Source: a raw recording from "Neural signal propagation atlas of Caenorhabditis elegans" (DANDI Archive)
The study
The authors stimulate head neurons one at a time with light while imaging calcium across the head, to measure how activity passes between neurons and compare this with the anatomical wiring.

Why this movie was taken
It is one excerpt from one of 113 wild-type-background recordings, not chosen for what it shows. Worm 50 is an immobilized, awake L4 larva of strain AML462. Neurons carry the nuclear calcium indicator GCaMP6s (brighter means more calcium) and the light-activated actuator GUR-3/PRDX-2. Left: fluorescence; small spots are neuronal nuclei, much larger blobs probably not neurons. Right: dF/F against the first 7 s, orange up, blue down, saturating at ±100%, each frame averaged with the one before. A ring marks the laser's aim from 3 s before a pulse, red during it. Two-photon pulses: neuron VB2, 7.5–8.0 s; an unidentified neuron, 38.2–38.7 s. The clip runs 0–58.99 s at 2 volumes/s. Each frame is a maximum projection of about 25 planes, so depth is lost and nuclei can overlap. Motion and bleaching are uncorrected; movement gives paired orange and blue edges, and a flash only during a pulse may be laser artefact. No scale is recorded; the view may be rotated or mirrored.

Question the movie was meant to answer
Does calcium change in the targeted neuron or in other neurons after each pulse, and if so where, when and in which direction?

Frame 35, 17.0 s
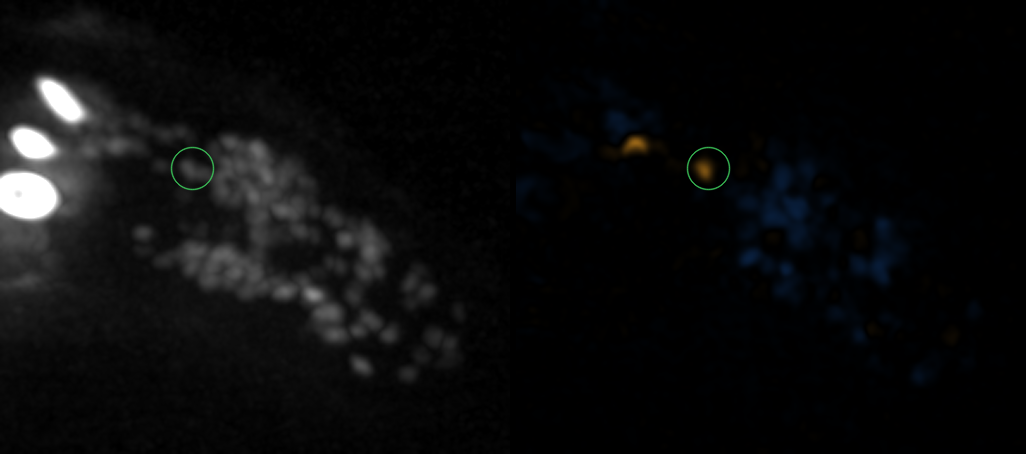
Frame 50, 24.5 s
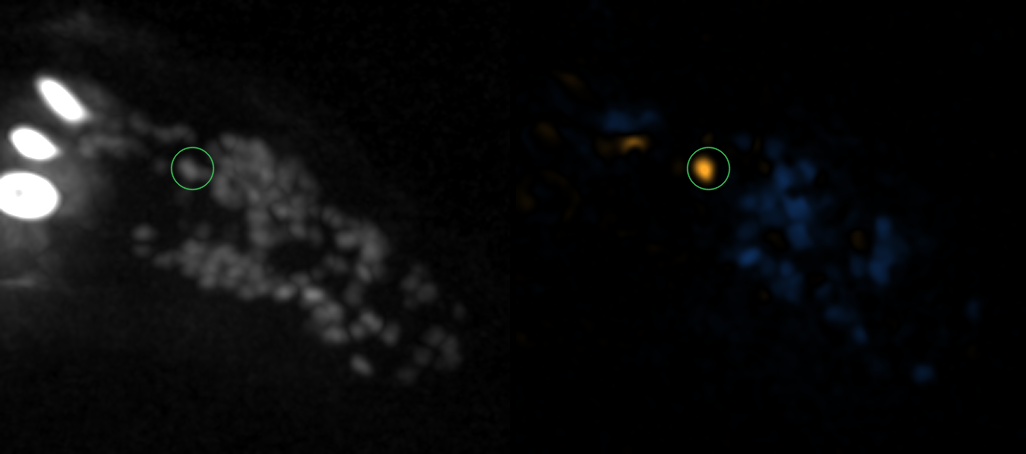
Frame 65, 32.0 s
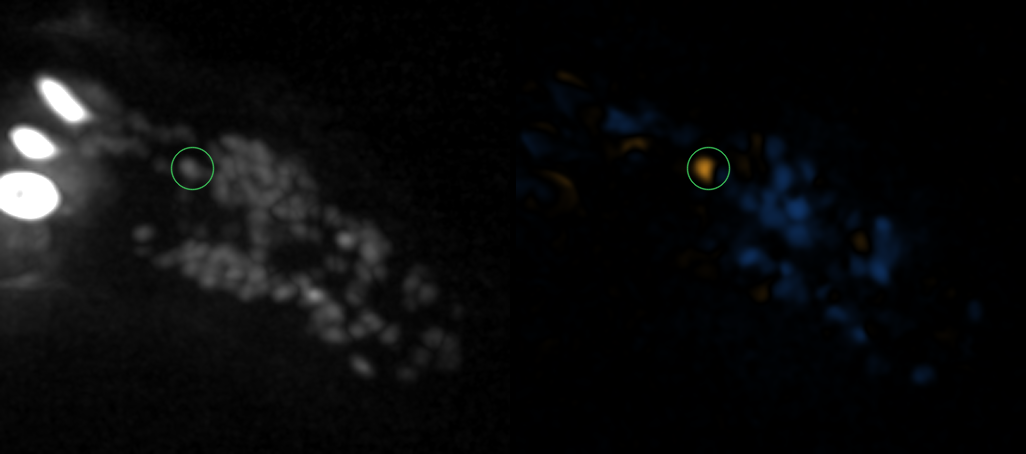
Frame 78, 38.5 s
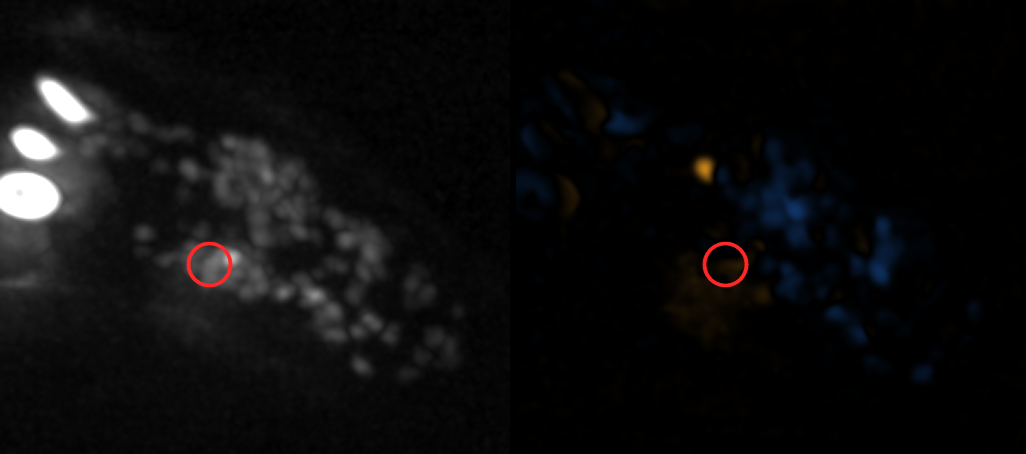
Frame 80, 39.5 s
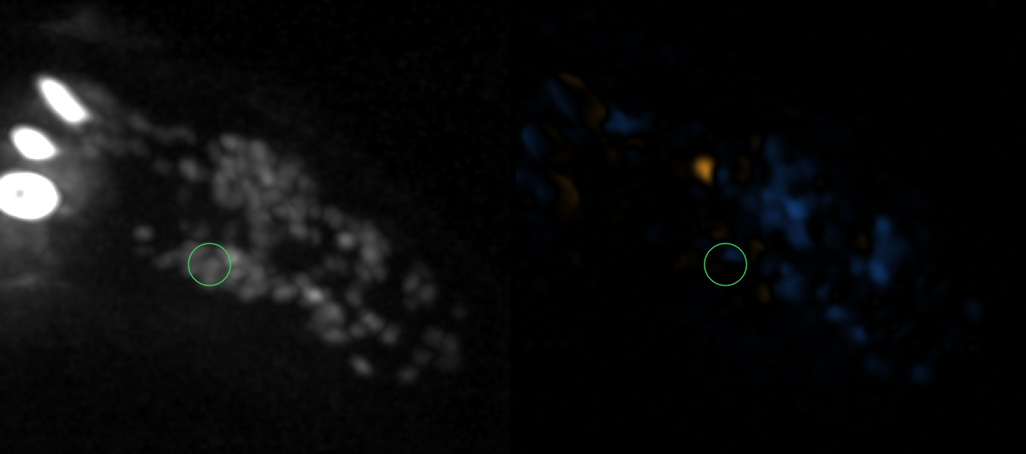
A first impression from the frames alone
The late pharynx-side responder sits where a nucleus had resisted the dimming. Frames: at about 15-25 s a small spot stays slightly above baseline while nuclei all around it dim. The nucleus that doubles at 52-57 s lies at what looks like the same place. The notes treat the late rise as new. Inference: one neuron may move against its neighbours in the first episode and rise strongly in the second, so it could belong to an opposing or state-switching group and not be a late relay from the second target. Overlap of two nuclei in depth is possible.

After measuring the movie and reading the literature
A worm neuron resists dimming, later brightens
In one immobilized worm, one spot kept its brightness while 10 of the 11 nuclei around it dimmed, and about half a minute later the same spot roughly doubled, but chance alone could link these two events and they do not show that the neuron opposes its neighbours.

What is missing comes first. The nucleus could not be followed in depth or named, so everything here concerns one spot in a maximum projection, in one excerpt of one worm.

The first reader saw a nucleus that stayed bright while its neighbours dimmed after the VB2 pulse, at what looked like the place of a late riser. That is there. Fitted centres of the early and late blobs agree within about 0.3 camera pixels after motion correction. At 14-25 s, 10 of 11 nearby nuclei fall by more than 15% and the spot does not. From about 50.5 s it climbs to nearly twice its start.

Two measurements qualify this. Alternate volumes sample this depth differently, and the early rise is strong in one set and weak in the other, +27% and +11%. Absence of dimming is therefore firmer than a rise. The late rise tracks the animal's sideways drift closely, r -0.96. It appears in both sets, stays centred after correction, and falls again while the drift is level, so I take it as mostly calcium, but a contribution from movement in depth is open. Taking a maximum over depth could merge two nuclei, and fading neighbours made the spot look more separate. Averaging in the colour panel does not create it, since it is in the raw panel. The excerpt hides whether this spot fluctuates like this all the time.

The interpretation does not follow. Across 53 spots, five were up early and four strongly up late; one overlap is unsurprising by chance, p = 0.34. Another early resister stayed nearly flat, and two late risers had been neutral. As for an opposing group, 11 of 23 dimmed nuclei recover as the spot rises, some beginning within half a second of it, but 12 do not. Fixed opposition to the whole set is not supported; opposition to part of it is not excluded. My earlier high late correlations with the dimmed set do not survive removal of trend and drift as evidence either way.

Nor does early resistance rule out a late relay from the second target. Onsets follow the target's by several seconds but not strictly by distance, which fits a slow spread or a change of state. One trial cannot separate them.

None of five other movies shows the configuration, but none repeats the target or has comparable dimming. The source paper already reports responses varying in amplitude, shape and sign with state and history, and related sign changes and opposing groups are in print. What remains is one ordinary anecdote. Depth tracking over the full recording would settle it.

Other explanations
1. Late relay of the second target. For: onsets after the target's. Against: 12 s latency, one trial, onset order not simply by distance ((319,326), far away, precedes N). Early resistance does not exclude it. About 30%, overlaps the main account.
2. Two nuclei overlapping in depth. For: projection; changed long axis. Against: centres agree within about 0.3 camera px. About 25%.
3. Depth shift or scan-direction sampling makes the early rise. For: excess concentrated in alternate volumes; its time course is shared (r 0.86-0.95) with (364,272), (340,265), (262,287). Against: those three dim; alternation and early change are not significantly related (rho 0.24, p 0.08). About 30% for the rise, low for the absence of dimming.
4. Drift, including depth, inflates the late rise. For: r -0.96 with drift. Against: both frame sets, fixed centre after correction, fall at 58-59 s with drift level. About 15% as the main cause.
5. Unmasking. Lowers the surroundings and makes N stand out; cannot brighten it in a maximum projection. Contrast only.
6. Opposing or switching group (first reader). For: early sign; 12 of 23 dimmers stay down while N rises. Against: 11 of 23 recover with N; chance suffices. About 10%.
7. Bleaching. Would not spare N or let 11 of 23 recover. Rejected as cause of the pattern.

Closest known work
Nearest: PMC10632145 (opened, passages). Same data set and same general fact: responses vary in amplitude, shape and sign with state. Differs: this spot is not described. Left as new: one anecdotal instance.
PMC8439659 (opened, passages): some neurons change sign of correlation with AVA on immobilization. Differs: condition change, not two pulses 30 s apart.
PMC13661047 (opened, passages): anticorrelated, long-lasting AVA and RME clusters, citing Kato et al. 2015. Differs: identified neurons, chemical stimuli, stable opposition.
PMC6624016, PMC7014571: seen only as search abstracts, not opened.

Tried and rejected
Offset of early and late orange spots: drift. Unmasking as cause of the rise: impossible in a maximum projection. Rule 'early resisters rise late': fails; (346,239) is +18% early and +12% late, while (192,265) and (193,250) were flat early (+4%, -3%) and rose late; overlap 1 spot, p = 0.34. Early-late correlation across nuclei 0.40 here, 0.17-0.69 in five other movies: not distinctive. Late correlation with dimmers: dropped, since it does not separate recovering from non-recovering ones after detrending. Resisting dimming is common over the head: 22 or 23 of 53 spots dim >25% depending on smoothing; N is unusual only in its patch.

